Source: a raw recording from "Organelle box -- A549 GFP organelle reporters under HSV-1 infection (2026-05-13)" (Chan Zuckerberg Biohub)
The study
Live A549 human lung adenocarcinoma cells, each well carrying one GFP-tagged organelle marker, were left uninfected or infected with mCherry-tagged herpes simplex virus 1 (HSV-1) at MOI 3 and imaged on a spinning-disk confocal every 3 h.

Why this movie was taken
It is one of 8 uninfected control fields (well D2) for the MAP4 marker, to be compared with 16 infected fields (well C2) shown with the same layout and fixed contrast. Top left: GFP-MAP4, a marker for microtubules, as a maximum projection that may not span the whole cell depth. Top right: label-free phase, one plane. Bottom left: the virus's mCherry channel, one plane; no virus was added to this well. Bottom right: Hoechst (DNA), one plane. 8 frames, at 0, 3, 6, 9, 12, 15, 18 and 21 h after virus was added to the infected wells; 0.352 µm per pixel. Fluorescence is shown with gamma 0.7 and the brightest parts can saturate. There is no correction for bleaching, drift or focus. Cells can move, divide or detach unseen between frames. Fields of one well may overlap and are not independent replicates. The field was not chosen for what it shows and may be uneventful.

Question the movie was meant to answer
Without virus, what do the microtubule marker, cell shape, cell number and nuclei do over 21 h, as a baseline for the infected wells?

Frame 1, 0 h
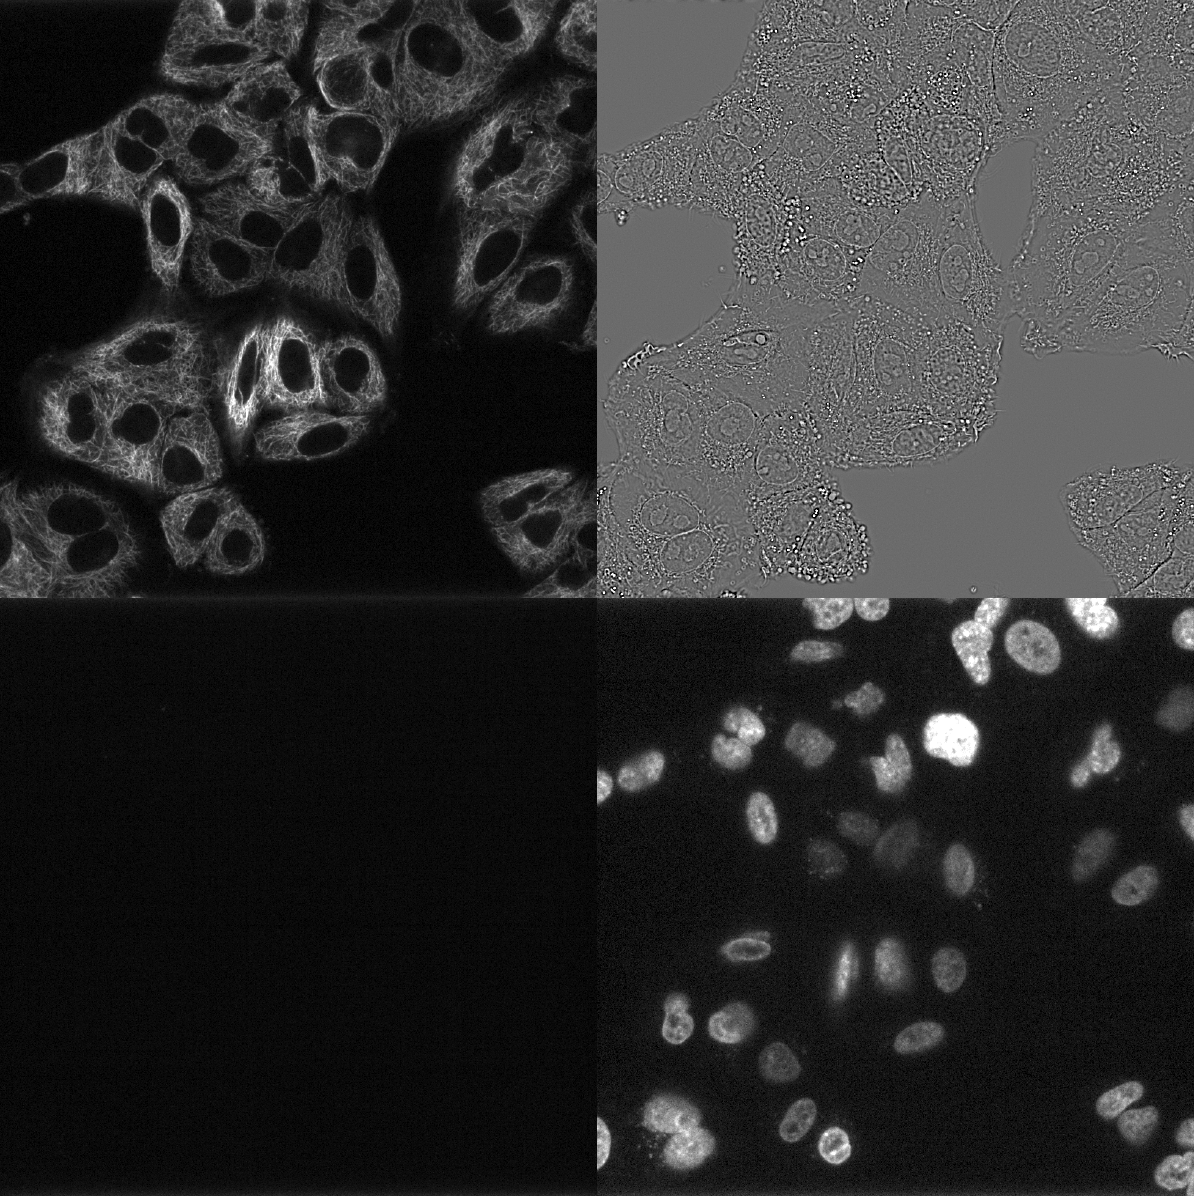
These A549 lung epithelial cells are growing as flat, cohesive islands, and each is built around an interphase microtubule network. MAP4 binds along the microtubule wall and, from other work, stabilises it, so GFP-MAP4 reports where microtubules run and how bundled they are, though its brightness also depends on how much tag each cell expresses. These tracks carry organelles and vesicles, and become the spindle at mitosis. HSV-1 is known to ride them by dynein to the nucleus and later to disturb the array, so this virus-free well shows what growth, crowding and repeated imaging do on their own.

At 0 h the cells look spread and mostly healthy. Fine MAP4 filaments fill the cytoplasm, curve around the nuclei and are excluded from them. A few narrow cells within one island have much brighter, denser arrays, probably from higher expression, bundling or greater cell thickness. I see no clear spindle or condensed mitotic chromosomes, so the cells appear to be in interphase. Nuclei are mostly smooth ovals with nucleoli visible in phase, but some are lobed or closely paired, and Hoechst intensity varies widely, which could reflect DNA content, dye uptake or focal height. The mCherry channel is essentially empty, as expected. Bare substrate between islands leaves room to spread and proliferate.

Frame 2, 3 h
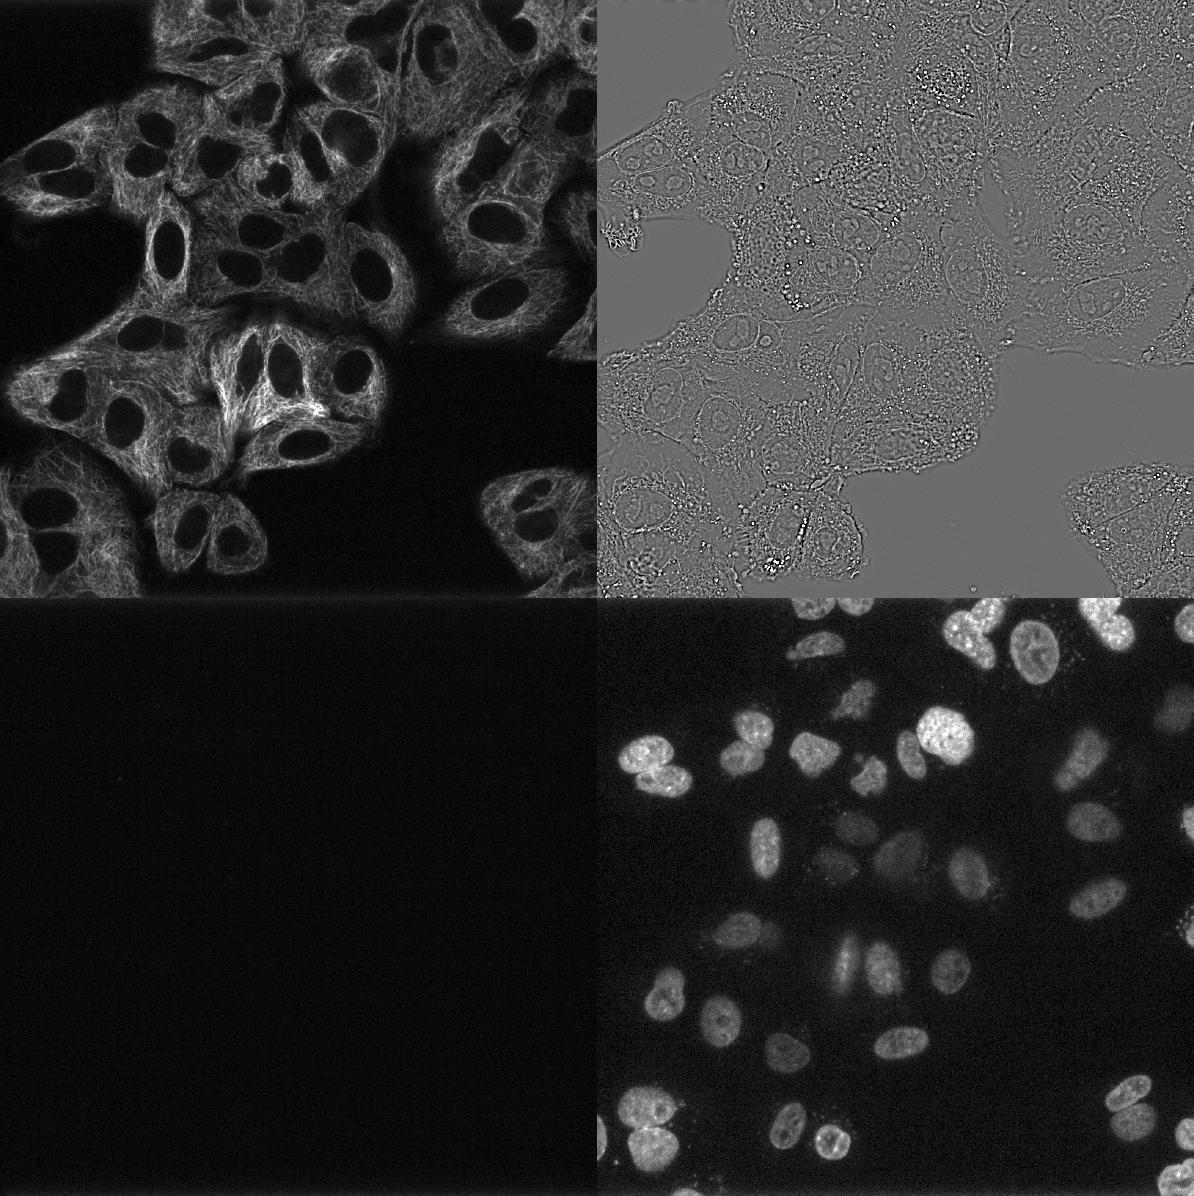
The islands are rearranging by collective migration while their cells stay in interphase. Cells on the right move toward the central island, and in phase their thin margins now nearly bridge the bare channel. MAP4 remains weak there, which suggests actin-driven lamellae running ahead of dense microtubules, although the projection may miss the thinnest edges. At the left tip, two cells strung out in a line have drawn together side by side. Both nuclei were already visible at 0 h, so this looks like migration rather than division.

Beside the brightest nucleus, an irregular Hoechst shape has become two separate nuclei. They were probably overlapping neighbours that slid apart, though a division between frames can't be excluded. No cell shows a spindle or condensed chromosomes.

MAP4 filaments stay continuous and bend around nuclei as cells change shape, and the brightest cells keep dense, rearranged bundles. The brightest nucleus has dimmed, which bleaching, dye or focus could explain. mCherry stays empty, so this remodelling occurs without virus.

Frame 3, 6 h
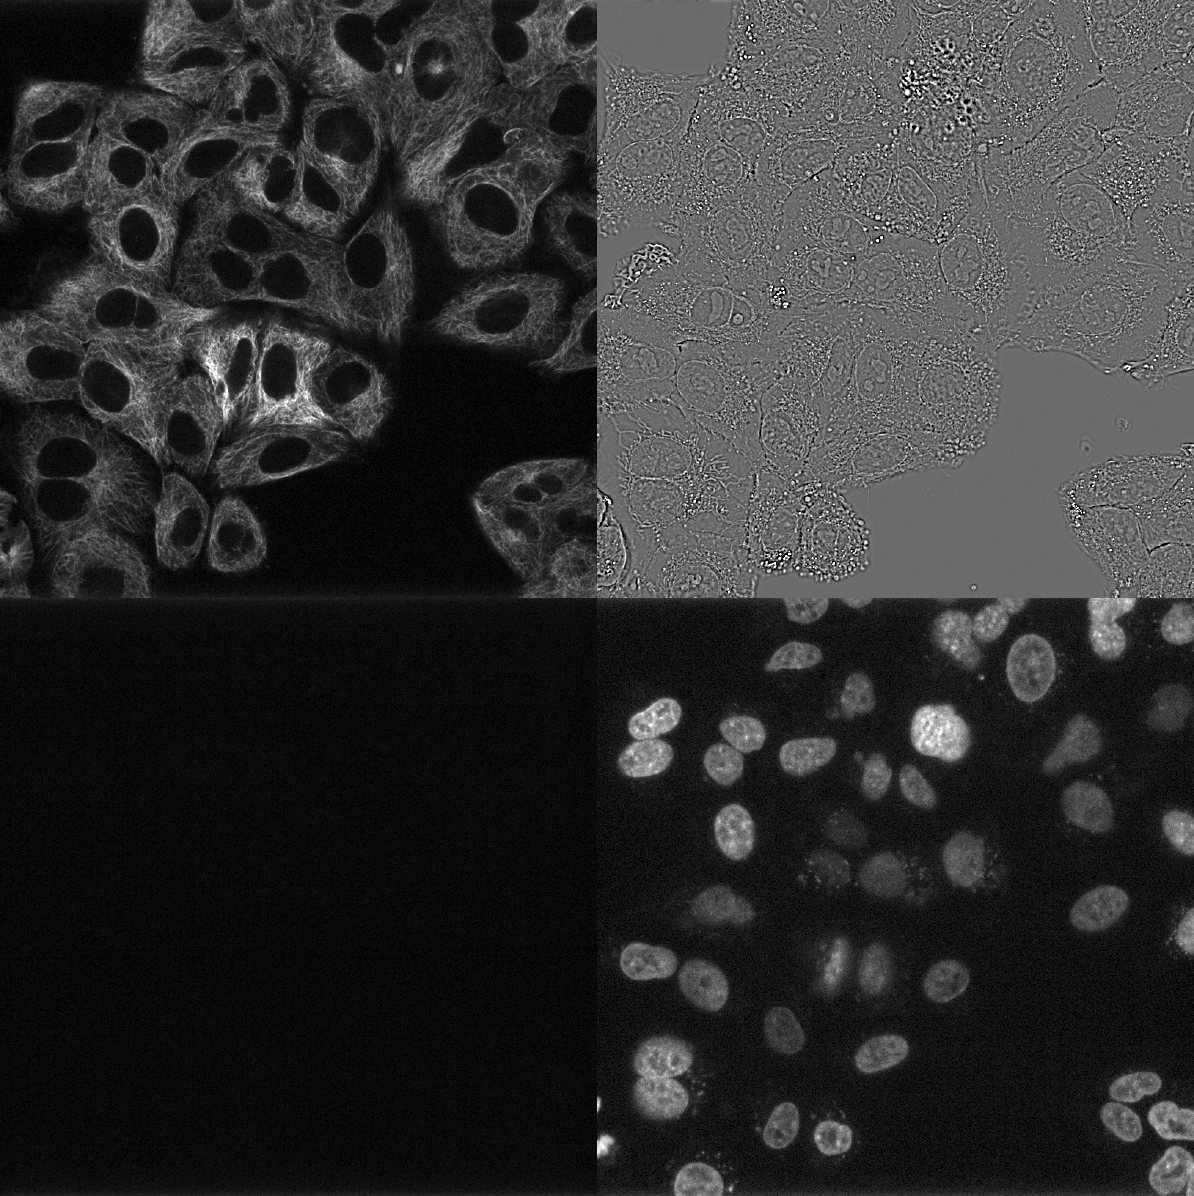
The cells keep spreading and closing gaps, but the first signs of division have appeared. Near the top, a bright MAP4 star lies over the middle of one large, smooth oval nucleus. It looks like an aster, microtubules radiating from a centrosome on the nuclear surface, so this cell may be nearing mitosis although its chromatin isn't condensed. At the lower left edge, a partly visible cell has a rounded outline, a compact bright Hoechst mass and a MAP4 fan spreading from one point. That combination fits late mitosis, though the cut-off view hides any sister.

Elsewhere cells stay in interphase. The left-tip pair has flattened into a broad front, and the narrow cell beneath it has widened while its nucleus changed from a long ellipse to a fuller oval. Several angular nuclei in the upper island are smoother, probably because neighbours and cytoskeleton squeeze them less; one keeps a small Hoechst-positive satellite, perhaps a micronucleus or bleb.

In phase, lamellae now close the channel between central and right islands, while MAP4 there stays weak, consistent with thin margins leading the dense array. Extra nuclei near the lower borders mostly reflect cells moving into view. MAP4 arrays remain filamentous and mCherry empty.

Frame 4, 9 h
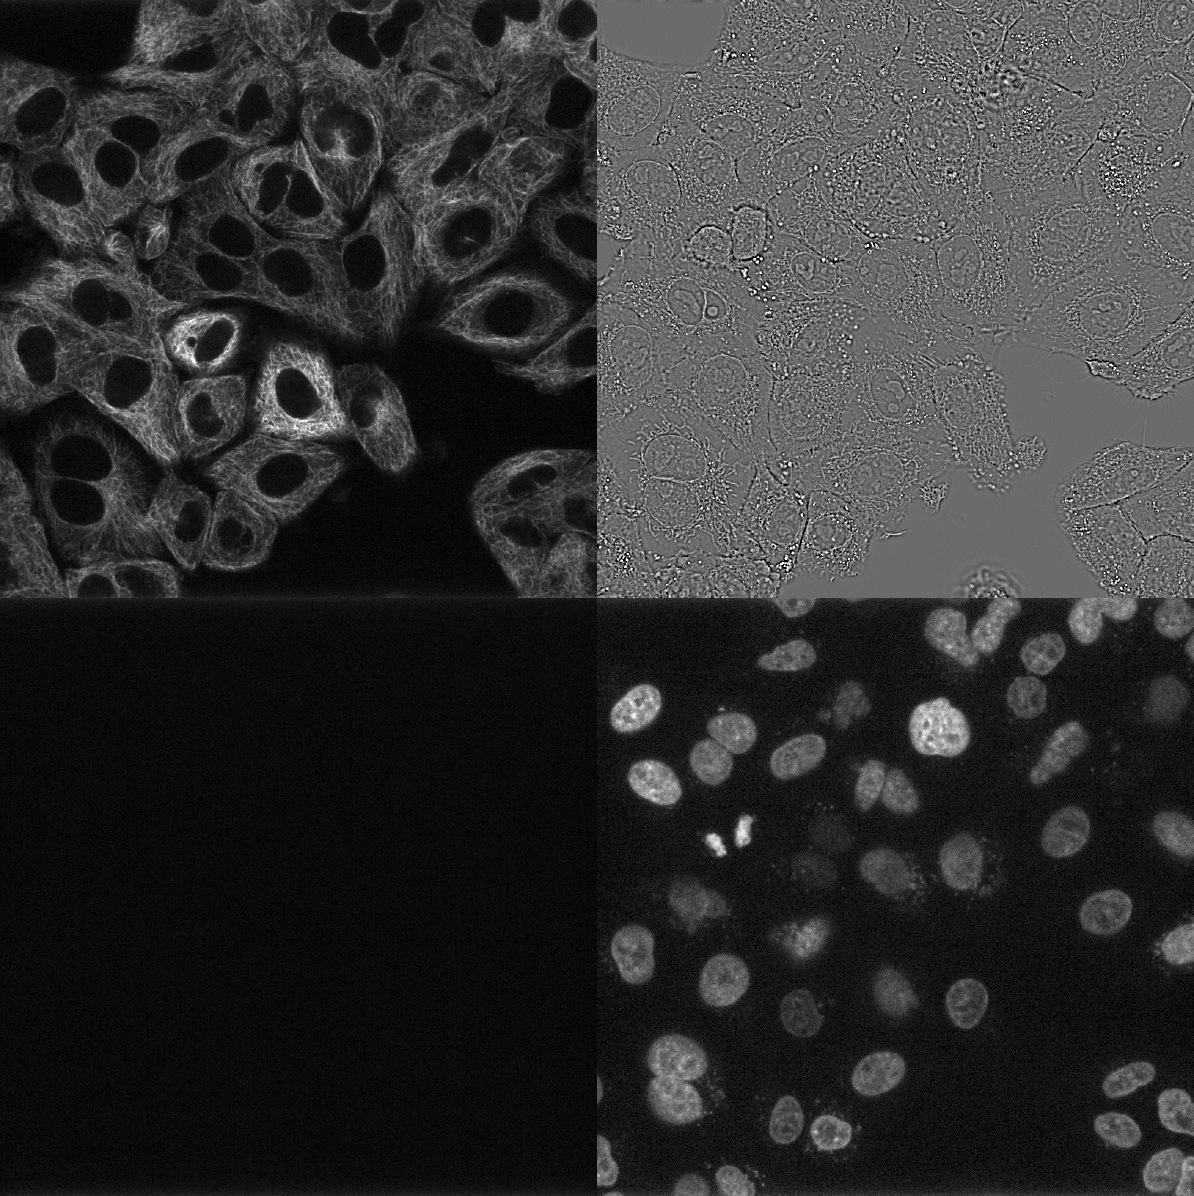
The population is now clearly cycling. In the left-central island, a cell that had one oval interphase nucleus at 6 h has become two small, rounded cells, each with a compact, very bright chromatin mass and its own MAP4 array. Its chromosomes have separated and the cell is in telophase or cytokinesis, so it completed the earlier stages between frames.

A second division probably occurred near the top: the large nucleus that lay under a MAP4 star at 6 h has been replaced by two smaller, decondensed ones, and the star has gone. This supports reading the star as an aster shortly before mitosis. A nucleus in the right island now carries a short, bright MAP4 bar, and the brightest nucleus has gained MAP4 foci; either cell may be approaching mitosis.

The rounded lower-left cell has given way to flat cells with filamentous MAP4, compatible with mitotic exit but still ambiguous at the edge. The bright-MAP4 cells have pulled apart, one contracting, while a neighbour at the island's edge elongates toward open substrate. A round, granular body with faint MAP4 now sits on the bare substrate at the lower edge, perhaps a loosely attached or dying cell. mCherry stays empty, so infected wells need this mitotic rounding as their baseline.

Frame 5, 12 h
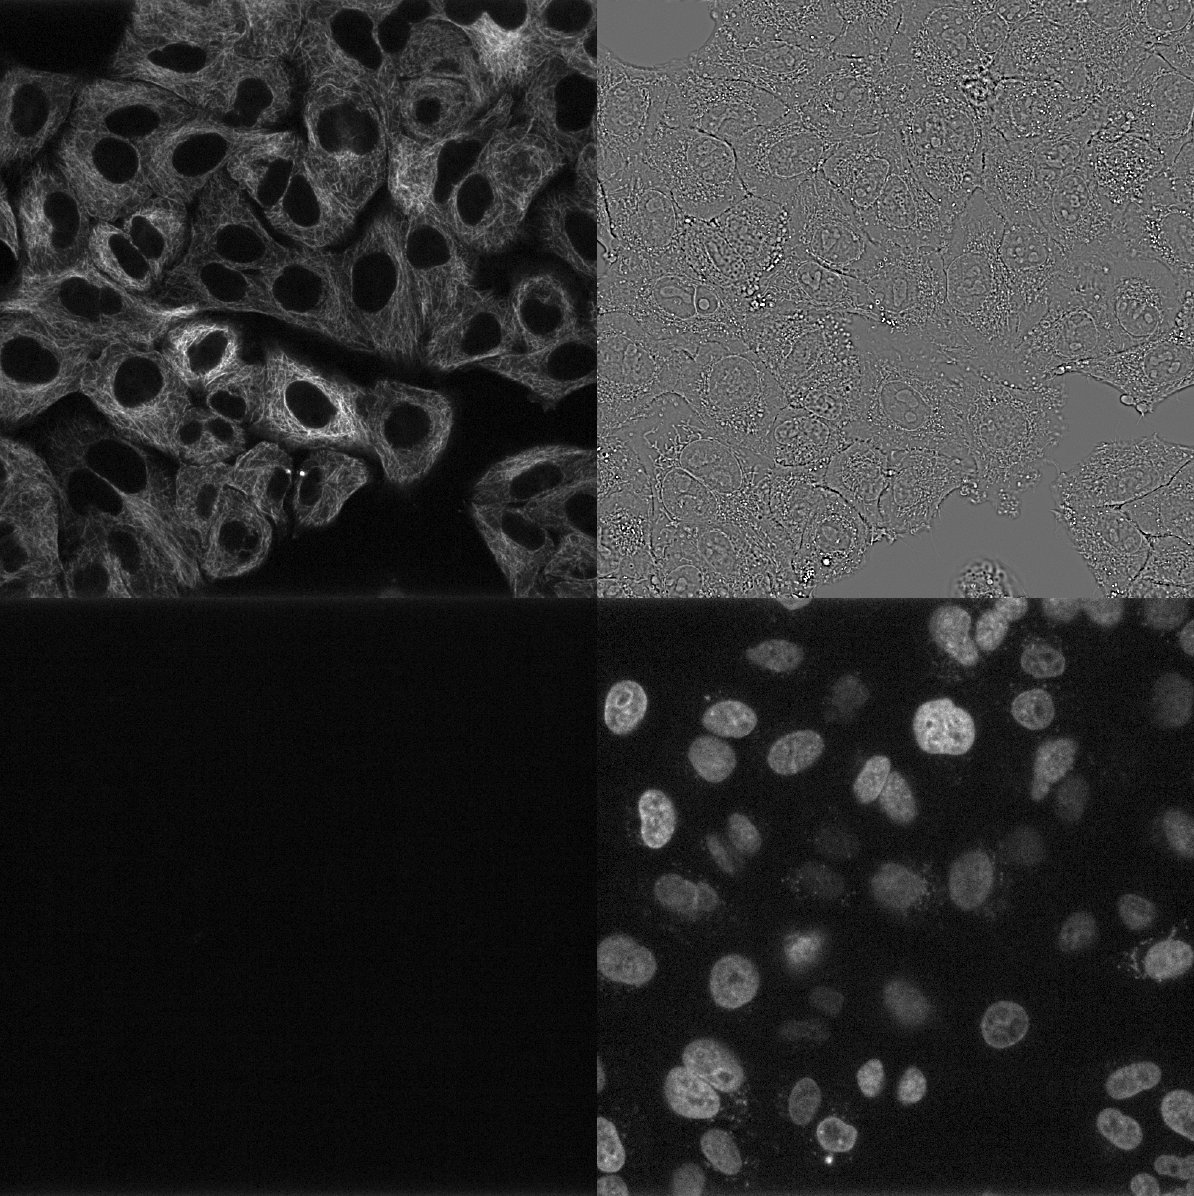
Division has accelerated, and several cells went through mitosis within this 3 h. The left-central telophase pair has exited: its compact chromatin has decondensed into two slim nuclei, each in its own filamentous MAP4 array. At the lower edge of the central island, one oval nucleus has become two smaller ones, with paired bright MAP4 foci between them. These are probably the dense microtubule bundles flanking a midbody, where the daughters remain tethered before abscission.

Two cells nearer the right island have also probably divided, each single nucleus replaced by a separated pair. One had MAP4 foci over its nucleus at 9 h. A dim nucleus beside the bright-MAP4 cells likewise became two, though overlap is possible there.

My guess about the brightest nucleus is weakened: it stays large and uncondensed, and its MAP4 foci have faded. The former elongating cell has fanned over bare substrate and its nucleus has rounded. mCherry stays empty, so proliferation and spreading together fill space here.

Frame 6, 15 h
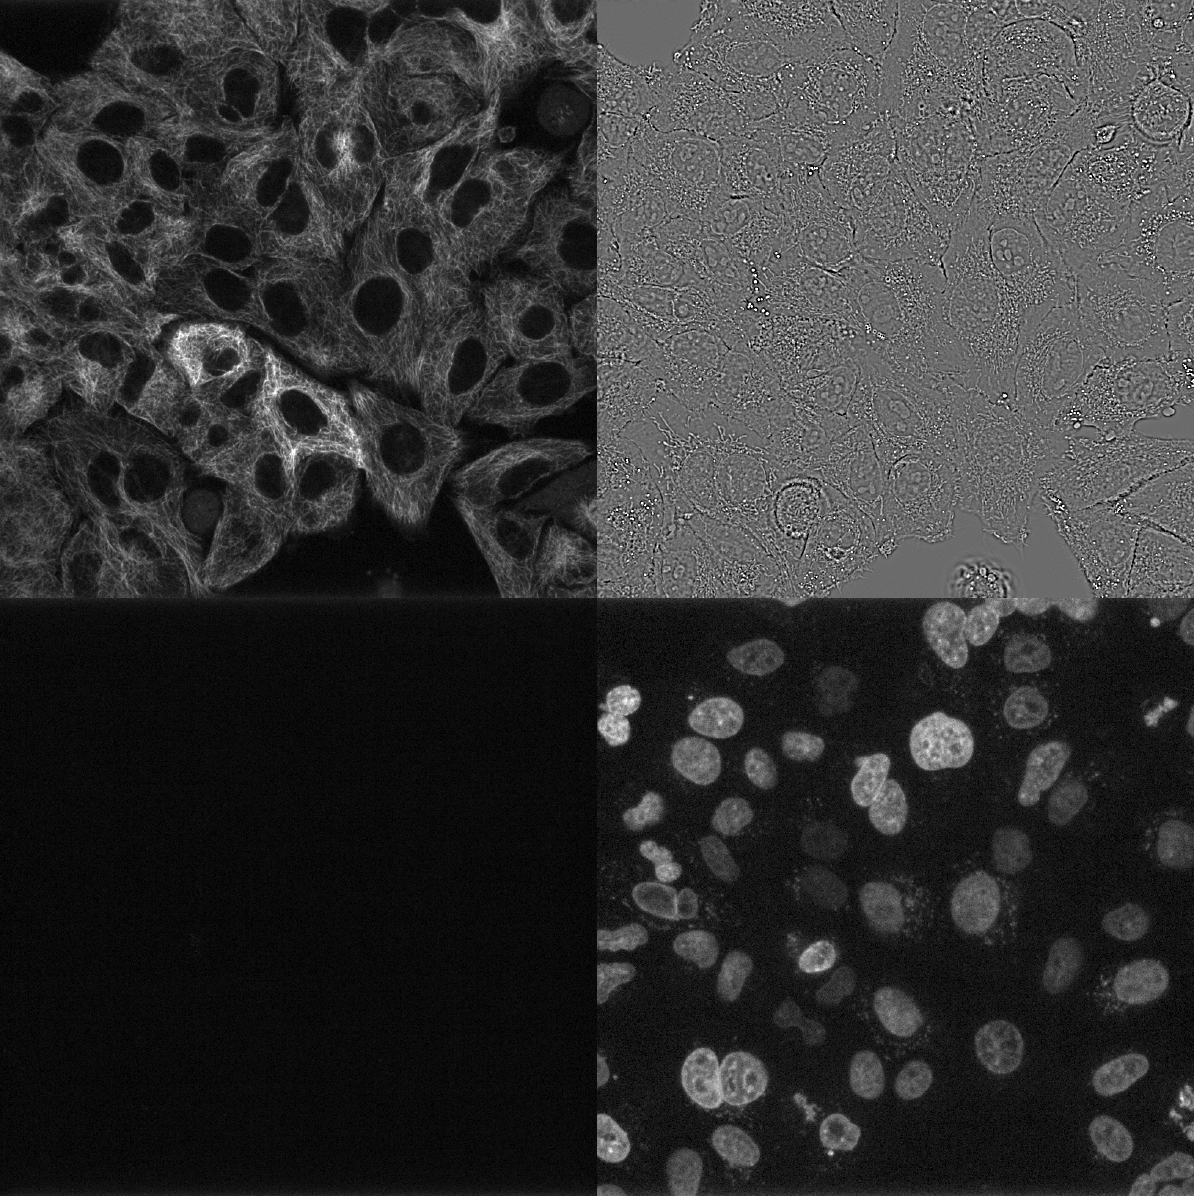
The mitotic wave continues, with cells now caught mid-division beside fresh daughters. One cell in the upper right and one at the lower border of the central island, both in interphase at 12 h, have rounded up around an irregular, condensed chromosome plate, consistent with late prometaphase or metaphase. A third, at the right edge, has condensed chromosome clumps but stays flat, and its MAP4 forms a bright aster, a spindle pole with radiating microtubules. In the rounded cells MAP4 is mostly diffuse and dimmer than in their neighbours, with only faint spindle-like specks in the upper one. Because the flat cell labels so strongly, MAP4 clearly stays on some mitotic microtubules; the rounded spindles more likely rise above the projected depth, though weaker binding may contribute.

In the left islands, several single nuclei have become smaller pairs, most clearly in the upper-left island. Other new nuclei there are lobed, probably still reshaping after mitosis, although segregation errors are possible. The lower-edge daughters have larger nuclei and have lost the paired MAP4 foci, so abscission is probably complete.

MAP4 foci over the brightest nucleus have returned more strongly, but its chromatin remains uncondensed, leaving its stage unresolved. In phase, the central cells have met the lower-right island, leaving only about 3% of the field bare. mCherry stays empty.

